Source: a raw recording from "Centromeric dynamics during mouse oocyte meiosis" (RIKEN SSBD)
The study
A collection of confocal time-lapses of mouse oocytes on SUMO, PIAS ligases, Sgo2 and PP2A at centromeres, and on centromeric cohesion.

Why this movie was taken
It is one of several recordings of oocytes expressing mNeonGreen-PIAS(dn)-Rec8f(nc)-CENP-C, a dominant-negative PIAS tethered to kinetochores through what is, by its name, a non-cleavable Rec8 fragment; companion recordings use a fragment that is, by its name, cleavable. Nobody chose this one for what it shows, so it may be uneventful. Left panel: fluorescence, a maximum projection of 10 planes 2.6 µm apart, so depth is lost; green is mNeonGreen on the fusion, magenta is H2B-mCherry (chromosomes). Right panel: transmitted light, middle plane only. Field 30 µm, 0.119 µm per pixel. 147 frames, about 6.02 min apart, 0 to 879 min; the meiotic stage at the first frame is not recorded, and no treatment time is given. Two frames are missing and black. Whole-field jumps are probably the microscope re-centring on the chromosomes. Images are smoothed, gamma 0.8, with one fixed contrast per channel for this movie alone, so a weak channel can show mostly background; bleaching is uncorrected.

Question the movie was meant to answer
In an oocyte expressing this fusion, where is its signal over time, and how do the chromosomes behave?

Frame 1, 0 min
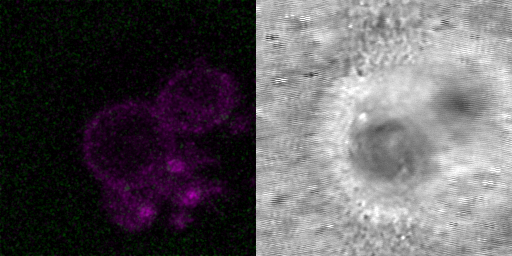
This is the nucleus of a fully grown mouse oocyte, which holds its homologues paired as bivalents through prophase arrest. On resumption, the nuclear envelope breaks down, chromosomes condense, a spindle assembles, and separase cleaves arm Rec8 at anaphase I. Shugoshin 2 and PP2A normally protect Rec8 at pericentromeres, so sister chromatids stay joined until meiosis II. The fusion uses CENP-C to carry a dominant-negative PIAS to kinetochores, testing whether local SUMO ligation matters for centromeric cohesion and chromosome behaviour. Its Rec8 linker should resist separase, so the PIAS fragment should stay tethered through anaphase.

The oocyte still appears to be in prophase I, with its germinal vesicle intact: transmitted light shows a smooth nuclear area amid granular cytoplasm, holding a dense, round nucleolus about 10 µm across and a second, blurred one. H2B-labelled chromatin wraps both as thin shells, the surrounded-nucleolus arrangement that in other work marks transcriptionally quiet, meiotically competent oocytes. The brighter chromatin clumps beside them are probably chromocentres, where pericentromeric heterochromatin clusters; no individual bivalents are resolved. The fusion's signal is barely above noise. A few faint specks lie on chromatin, but I cannot yet call them centromeres; the protein may be scarce or still accumulating.

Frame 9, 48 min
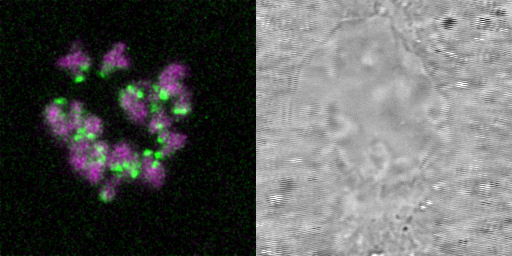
The oocyte has resumed meiosis, breaking down its germinal vesicle and entering prometaphase I. The nucleoli are still intact at 12 min, but by 18 min only a remnant remains and chromatin has collapsed off them into strands; by 24 min the nuclear outline is lost. Cdk1 activation probably drives this by disassembling lamina and nucleoli and activating condensin. H2B-labelled chromatin then compacts until separate chromosome bodies, probably bivalents, stand apart by 42 to 48 min.

The fusion appears as discrete foci at 24 min and keeps brightening through 48 min, mostly at chromosome edges, as expected for CENP-C at kinetochores. Nuclear breakdown may have admitted cytoplasmic protein, or its kinetochore binding or synthesis may have risen; these frames cannot separate these.

By 48 min the chromosomes surround a central gap, many with foci facing inward and arms outward. In other mouse oocytes this belt forms around the young spindle, which is probably assembling here, though microtubules are unlabelled. Transmitted light also shows a thin boundary around the chromosomes by 42 to 48 min, perhaps membranes or organelles gathering about that spindle.

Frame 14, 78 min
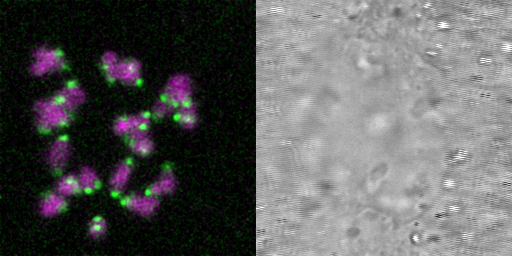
The oocyte stays in early prometaphase I, and its chromosomes are spreading apart and resolving from one another rather than congressing. The crowded belt of 48 min loosens steadily, and its span along the longer direction grows from about 19 to 23 µm by 78 min, with clear gaps between individual bodies. Growing microtubules, with motors acting on chromosome arms, probably push the chromosomes outward; further condensation probably sharpens them.

The fusion remains on kinetochores as compact foci, with no clear further rise in brightness. Foci that mostly faced inward at 48 min now point in varied directions, and a few elongated bodies carry a focus at each end about 4 µm apart. These are probably bivalents with homologous centromeres at opposite ends, still linked by arm cohesion and chiasmata. Stretching by early microtubule attachments is possible, but rotation into view would look similar. Their axes share no direction, and no metaphase plate has formed, so stable biorientation is not yet evident.

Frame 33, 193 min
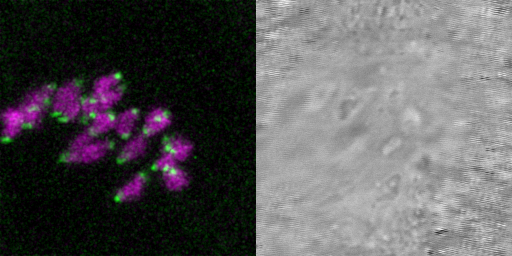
The oocyte is moving from prometaphase I into congression: its bivalents first spread further and stretch, then turn onto a common axis and begin gathering into a plate. The chromosomes are most dispersed at about 102 to 126 min, spanning nearly 30 µm, and a few bivalents become thin rods with fusion foci at opposite tips, up to about 6 µm apart versus 4 µm earlier. Opposing kinetochore pulling is the likely cause, and their persistence as single bodies argues that arm cohesion and chiasmata still hold homologues together. In other mouse oocytes, KIF11 elongates the round early spindle and thereby stretches bivalents (PMC12457643).

From 157 min more bivalents lie parallel, and by 193 min they form a loose, uneven band perpendicular to that shared axis, as expected when a bipolar spindle biorients them. Several are now shorter and thicker, perhaps from eased tension or tilt.

The fusion stays confined to kinetochores. Its foci dim somewhat after about 132 min while the H2B signal holds steady, which favours bleaching or loss from kinetochores over defocus. The fusion has not visibly blocked alignment; no homologue separation is seen.

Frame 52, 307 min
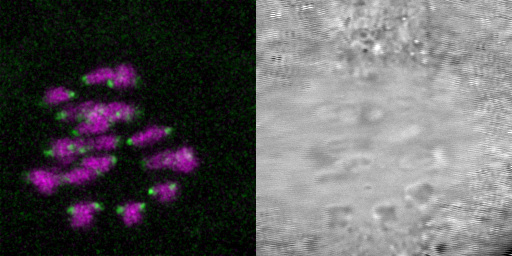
The oocyte remains in late prometaphase I: its bivalents gather briefly into a plate-like band, then spread again along the spindle axis. The band tightens from about 17 to 13.5 µm along that axis at 199 min, but it loosens from 205 min and spans about 20 µm by 223 to 229 min. Chromosomes are still scattered along the axis at 307 min. Unequal or still-correcting kinetochore attachments probably keep them off the equator, though delayed congression cannot be assigned to the fusion without a control.

Bivalents with fusion foci at opposite ends now lie nearly parallel, and transmitted light shows streaks along the same axis in a granule-free zone, probably the spindle. The common axis turns by roughly 25 to 30° between 193 and 307 min, by spindle or whole-oocyte rotation. At one spindle edge, two bivalents hold paired foci inward while their arms bulge outward, suggesting that microtubules pull the kinetochores while the arms are excluded.

The fusion stays at kinetochores, and its foci fade steadily while H2B does not, perhaps from bleaching or reduced binding. No coordinated homologue separation is visible.

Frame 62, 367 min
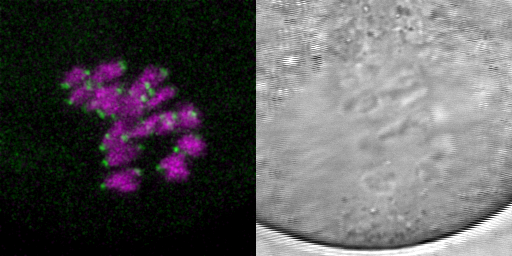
The oocyte continues late prometaphase I and is now partly congressing its bivalents, though no tight plate forms. Chromosomes far along the spindle axis move inward: their spread falls from about 20 to 14 µm, most of it after 343 min, probably as biorientation and plus-end-directed forces draw them toward the equator. At 355 min several bivalents stand side by side with fusion foci at opposite ends, but by 367 min they still form an uneven, curved array.

Two bivalents that held their arms outside the spindle remain at its edge with foci inward, so they lag the rest. The shared axis turns another 10 to 15°. The oocyte surface, glimpsed at the field edge from about 289 min, comes further into view, but the chromosomes do not clearly approach it (the gap is about 7 µm at 367 min), so this probably reflects re-centring rather than spindle migration.

The fusion stays at kinetochores, dimming only slightly further, and homologues remain joined, so anaphase I has not begun.

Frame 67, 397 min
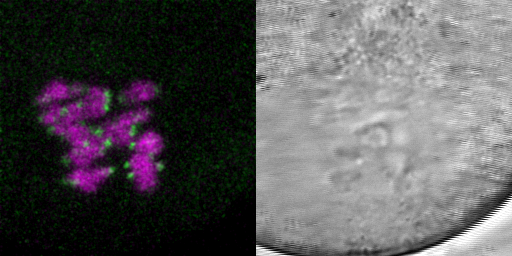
The oocyte stays in late prometaphase I, with bivalents still sharing a spindle axis but repeatedly shifting along it rather than settling at the equator. The set first lengthens along that axis, from about 14 to 17 µm by 379 min, then shortens step by step to about 14 µm by 397 min. Attachments that pull bivalents back and forth could cause this, although tilt would look similar. By 385 min many lie parallel, and one bivalent is drawn into a thin rod about 5 µm long with fusion foci near its tips through 391 min. This fits opposing kinetochore pulls resisted by arm cohesion. At 397 min the thin rod is no longer evident, through relaxation or tilt.

The two lagging bivalents move close together but still sit apart from the main group. From 391 min their stack shows a focus on its outer side as well as the inner ones, so one may be turning toward biorientation, though the projection cannot prove it.

The fusion remains on kinetochores, with only a slow dimming. Homologues have not separated, and the gap to the cortex is still about 7 µm.

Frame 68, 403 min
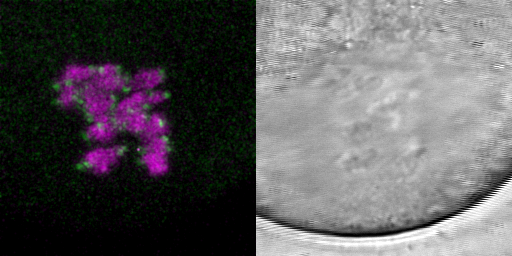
The oocyte remains in late prometaphase I, and its bivalents draw slightly closer to the equator without forming a tight plate. The set shortens along the spindle axis from about 14 to 13 µm, while its width across the axis stays near 16 to 17 µm. This extends the shortening under way since 379 min, making gradual congression more likely, although spindle tilt could also foreshorten the projection.

The lagging pair now shows clear fusion foci on its outer side, while the inner foci that dominated earlier are faint. The upper bivalent also touches the main group. These changes fit rotation or attachment to both poles, but loss of the inner foci from focus could look similar. A neighbouring bivalent still spans about 5 µm between end foci; a doublet at one end may be its two sister kinetochores.

The fusion stays on kinetochores, with homologues joined and the cortical gap about 6.5 µm.

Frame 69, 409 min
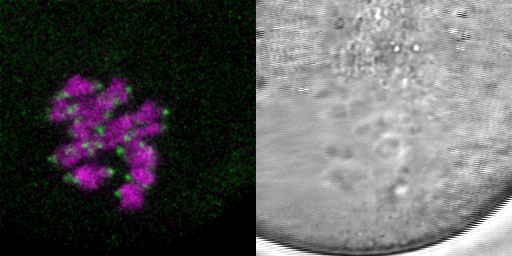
The oocyte remains in late prometaphase I, and its bivalents loosen again instead of tightening at the equator. Their spread along the spindle axis returns from about 13 to 14.5 µm, so the shortening at 403 min was not a lasting step toward a plate. Unstable attachments or spindle tilt could both produce this back-and-forth.

The lagging group now forms a column of three bodies, with clear fusion foci on their inner sides and arms bulging outward. Outer foci, clear at 403 min, are not evident here; kinetochores on the two sides may be passing in and out of the imaged planes, so one frame neither confirms nor rules out a turn toward biorientation. The outermost body lies about 1 µm nearer the cortex, with a gap of roughly 5.5 µm, whereas a neighbouring bivalent keeps its distance, so the whole spindle has not migrated.

That neighbour holds fusion foci at opposite ends about 5 µm apart, with two foci at one end in both frames, strengthening the reading of sister kinetochores. The fusion stays on kinetochores, and no coordinated homologue separation is seen.

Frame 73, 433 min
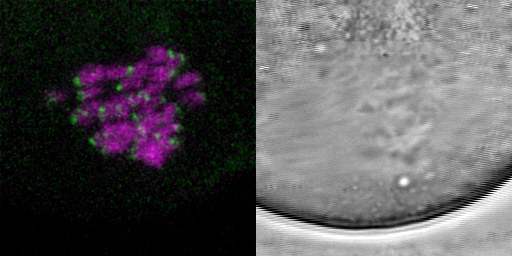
The oocyte remains in late prometaphase I: its laggards rejoin the other bivalents, but it still forms no tight plate. From 409 to 433 min the spindle axis turns by roughly 10°. By 427 min the bivalents lie in parallel rows, some about 10 µm or more long with fusion foci partway along, so these rows are probably several bivalents in line or overlapping rather than single stretched ones.

The lagging column closes on its neighbour, and its outermost body moves back to about 6.5 µm from the cortex. From 415 min fusion foci mark the column's pole-facing side as well as its inner side, as expected if these bivalents are attaching to both poles.

At 433 min the set lengthens along the spindle axis from about 14 to 17 µm. A faint body with a fusion focus appears beyond one side of the group, and two others stand apart on the opposite side. They may be misaligned bivalents rotating into the imaged depth; early loss of homologue linkage is possible but unproven in one frame. No coordinated anaphase is seen.

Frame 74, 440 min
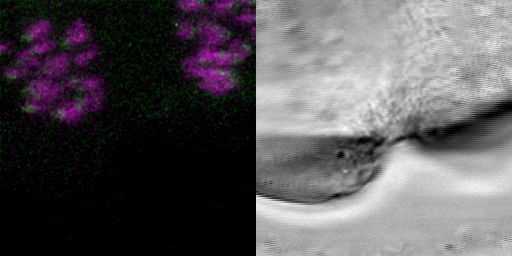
The oocyte has entered anaphase I and begun cytokinesis without first forming a tight metaphase plate. H2B-labelled chromosomes now form two sets, centred about 19 µm apart with roughly 9 µm of clear space between them, along much the same axis the bivalents shared. APC/C activation and separase cleavage of arm Rec8 probably released the homologues, and spindle elongation would widen the gap. No chromatin bridge is visible, though the field cuts off part of both sets. Some other oocytes in this set of recordings also go from one mass to two widely separated sets within a single 6 min step, so the speed needs no special explanation.

The surface has folded inward opposite the gap, consistent with an actomyosin furrow positioned by the central spindle.

The fusion persists as weak patches on the chromosomes, fainter than at 433 min, particularly on one set. H2B dims at the same time, so depth or defocus probably accounts for part of this, and loss from kinetochores is not shown. The non-cleavable linker has therefore not prevented bulk chromosome separation, but sister cohesion and correct segregation cannot be judged yet.

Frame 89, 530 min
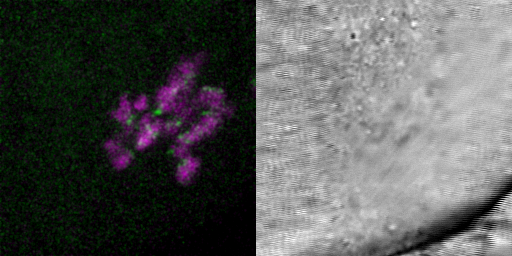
The oocyte is passing from anaphase I into meiosis II without visibly rebuilding a nucleus. At 446 min the two sets are further apart, about 12 µm between their edges; from 452 min only one is in view. That set packs to about 10 by 7 µm by 470 to 482 min, with no nuclear outline, as in other mouse oocytes, where Cdk1 activity rises again without an intervening interphase. The fusion's foci line mainly one edge at 458 to 470 min, away from the other set, as expected if kinetochores led poleward. Their recovery as bright points, together with the H2B signal, argues that the weak patches at 440 min reflected depth, defocus or motion, not wholesale loss of the fusion.

The cluster loosens by 500 min and scatters quickly, spanning nearly 20 µm at 524 min with one body well apart. A meiosis II spindle is probably assembling and pulling chromosomes apart: faint streaks in a granule-free zone run along the same axis as the longer chromosome rows. No plate has formed. The scatter could be normal prometaphase II or early sister separation; overlap prevents counting chromatids. The other set lies out of view, so polar body completion is unconfirmed.

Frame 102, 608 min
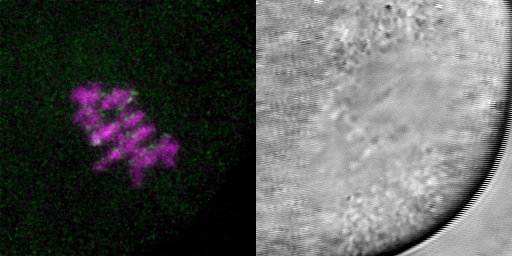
The oocyte has built a bipolar meiosis II spindle and is aligning its chromosomes across it, although the plate stays broad and uneven. At 542 min the chromosomes form two clumps plus an outlying body; by 554 min they form one band about 15 µm long. Transmitted light shows streaks crossing that band at nearly right angles, probably spindle microtubules. The axis lies roughly parallel to the nearest cortex, as in other metaphase II oocytes.

Alignment is not steady: the band looks staggered at 566 min, loosens at 584 min and narrows again by 596 min. At 608 min several rods lie parallel to the spindle axis, suggesting tension or arms drawn along microtubules. Sustained alignment weakens my suggestion of widespread early sister separation at 530 min, since joined sisters biorient readily, but overlap could hide single chromatids.

The fusion remains in small foci on the chromosomes. They are weaker than on the packed set at 458 to 506 min but hold steady across this interval. No anaphase II is visible.

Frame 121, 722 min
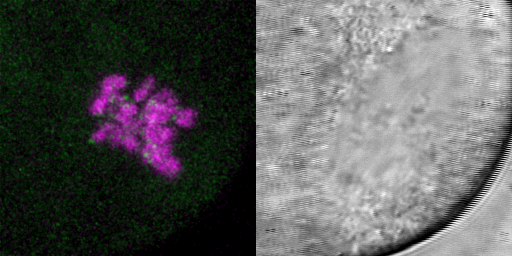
The oocyte is held in a metaphase II-like state, with its chromosomes across the spindle but never settling into a tight plate. The band is most compact at 662 min, about 8 µm along the spindle axis, where granule-free zones flank it as expected of two half-spindles. It then loosens to about 12 µm by 722 min, and separate rods project toward either side. In other oocytes, Emi2 restrains APC/C here until fertilisation, which probably explains the absence of anaphase II.

At 686 min a rod about 3 µm long stands apart with one fusion focus facing the plate; by 704 min a similar rod touches the main group. At 722 min another body carries a focus at its outer tip, as if its kinetochore were pulled poleward. Unstable attachments or spindle tilt could explain the broadening, but weakened sister cohesion is again possible; paired and single chromatids cannot be distinguished. The fusion persists as sparse, weak foci, without sustained dimming.

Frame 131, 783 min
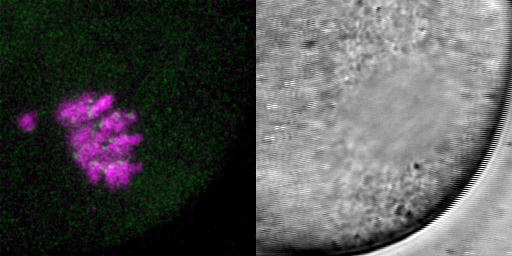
The oocyte remains in a metaphase II-like state, but it now fails to keep every chromosome on the plate. The band is compact at 741 min, loosens to about 12 µm along the spindle axis within one step, and tightens again by 783 min, with rods lying parallel to that axis.

One body about 2 µm across separates from the group by 765 min, lies nearly 5 µm away on one polar side at 771 and 777 min, and is still about 2.5 µm away at 783 min. This outlasts earlier fluctuations and suggests a kinetochore attached to one pole, or detached. A second rod lies about 3.5 µm beyond the plate's end at 771 min; at 777 min a similar rod projects from that end, so it has probably rejoined.

These bodies keep weakened sister cohesion possible. Each holds roughly 4% of the projected H2B signal, which would suit a smaller joined pair or a single chromatid of a large chromosome, so misaligned intact chromosomes remain equally plausible. The bulk stays together, arguing against anaphase II. The fusion persists as weak foci, mainly within the plate.

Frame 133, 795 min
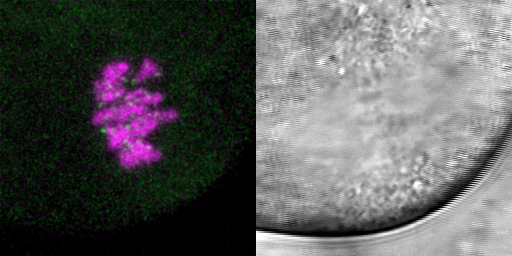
The oocyte stays in a metaphase II-like state and appears to draw its stray chromosome back to the plate. The isolated body, about 2.5 µm from the group at 783 min, appears to touch the same side at 789 min and can no longer be told apart by 795 min. Microtubule capture followed by congression probably explains this, although overlap in projection could hide a remaining gap. Its return makes a misaligned intact chromosome somewhat more likely than a free chromatid, without excluding the latter.

On the opposite polar side, a rod projecting from one end of the plate at 789 min becomes a nearly separate body about 1 µm away at 795 min, with a faint fusion focus on its outer edge. Poleward kinetochore pulling could cause this, but one frame cannot establish loss of alignment. Granule-free zones flank the plate, supporting a bipolar spindle, while the bulk stays together without anaphase II. Fusion foci remain sparse, with one brighter at the plate's edge.

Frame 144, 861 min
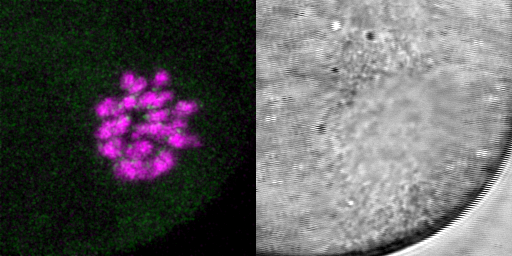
The oocyte is still in a metaphase II-like state, and its spindle is probably tilting toward the viewing axis, opening the plate into a rosette. The chromosome set broadens along the former spindle axis from about 10 to 12 or 13 µm, mostly by 807 min, while its other dimension stays near 13 µm. From 831 to 849 min many rods still share that axis; by 861 min separate bodies ring a small central gap, with faint fusion foci mainly facing inward, as expected of a plate seen obliquely or end-on. The granule-free zone also becomes rounder and its two flanks less distinct, supporting tilt. Genuine plate loosening could contribute.

A rod stands apart or nearly so on the polar side from 819 to 849 min, so the outlier at 795 min was probably not a one-frame fluctuation, though its identity is uncertain. I can distinguish roughly 20 to 25 bodies, but overlap makes this a minimum, so it cannot tell 20 joined sister pairs from a mixture of pairs and single chromatids. No two-way separation marks anaphase II.

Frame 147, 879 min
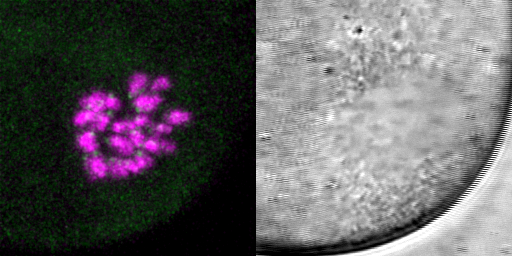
The oocyte ends the recording still in a metaphase II-like state, with its chromosomes opening further into an irregular ring rather than dividing. Bodies clumped at 861 min are easier to tell apart by 873 min, and by 879 min an arc of them lies across a cleft of about 1 to 2 µm from the rest, as the set widens from about 12.5 to 14 µm. Continued spindle tilt probably explains much of this, though genuine plate loosening remains possible.

Several faint fusion foci face the cleft from both sides, whereas anaphase kinetochores should lead away from it, so this is unlikely to be the start of anaphase II. I distinguish roughly 20 bodies, unequal in size. Overlap makes this a minimum, so joined pairs and single chromatids may both be present and cohesion cannot be established.

The fusion thus persists at kinetochore-like foci, weakly, to the end. Bulk homologue separation occurred despite it, while alignment stayed imperfect in both divisions; without a control, that cannot be attributed to the fusion.

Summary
The oocyte leaves prophase arrest, divides its homologues and stops in a metaphase II-like state. At 0 min, chromatin surrounds the nucleoli of an intact germinal vesicle. The envelope breaks down at about 18 to 24 min, probably through Cdk1, and separate bivalents appear by 42 to 48 min. They disperse across nearly 30 µm by 102 to 126 min, then turn onto a shared spindle axis by about 193 min, where opposing kinetochore pulls probably stretch them while arm cohesion and chiasmata hold homologues together. They form a plate-like band at 199 min, lose it, shift along the spindle for hours and are still uneven at 433 min. By 440 min two sets lie about 19 µm apart and a furrow has formed, implying arm-cohesin cleavage by separase. The retained set compacts without rebuilding a nucleus, scatters by 518 to 530 min and aligns on a second spindle by 554 min. It then loosens and recompacts repeatedly without anaphase II, probably because Emi2 restrains APC/C (as in PMC11811201), and opens into a rosette by 861 to 879 min, probably through spindle tilt.

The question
The movie answers this partly. The fusion is barely detectable at 0 min, forms foci from 24 min, is brightest at about 48 to 132 min, and marks opposite ends of many bivalents through meiosis I, as expected at kinetochores. The foci fall to about half by 403 to 433 min while H2B holds steady, persist clearly after anaphase I (458 to 506 min), then stay weak but constant from about 518 min to the end. Bivalents align imperfectly, homologues separate in bulk by 440 min, and meiosis II chromosomes align broadly with occasional strays. The 20 to 25 bodies seen late are a minimum, so cohesion and correct segregation remain unproven. The foci keep about 90% of their pre-anaphase contrast after anaphase I here, but only 50 to 60% in two other oocytes with this fusion and three with the cleavable linker, so these movies do not cleanly separate the linkers. Without uninjected oocytes, a kinetochore marker or a PIAS activity readout, no defect can be assigned to the fusion.

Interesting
1. Anaphase I follows an uneven array, with possible stray bodies at 433 min and two distant sets at 440 min. The spindle checkpoint of mouse oocytes is reported to tolerate rare misaligned bivalents (PMC3898714), or it may be weakened here. I am moderately sure of the pattern, not the cause. Mad2 imaging, checkpoint inhibition and catalytically inactive or untethered PIAS controls would test it.

2. Meiosis II chromosomes stray from the plate, one by nearly 5 µm at 771 to 777 min. These strays are about 3 to 4 µm² in area. Two other oocytes with the same fusion scatter smaller bodies (about 2 µm² where measured) around the plate, as single chromatids would appear, while one with the cleavable linker ends as a neat ring of about 20. Centromeric cohesion may thus fail to different degrees, but few oocytes were compared. My confidence is low. Chromosome spreads with kinetochore and Rec8 staining would decide.

3. The fusion's foci halve during meiosis I, while a diffuse haze within the oocyte, darker outside, more than doubles between 433 and 879 min. This could mean reduced kinetochore binding while synthesis continues, not bleaching alone; autofluorescence or changing depth could mislead. My confidence is moderate in the trend, low in its cause. Uninjected controls, FRAP and endogenous CENP-C staining would help.

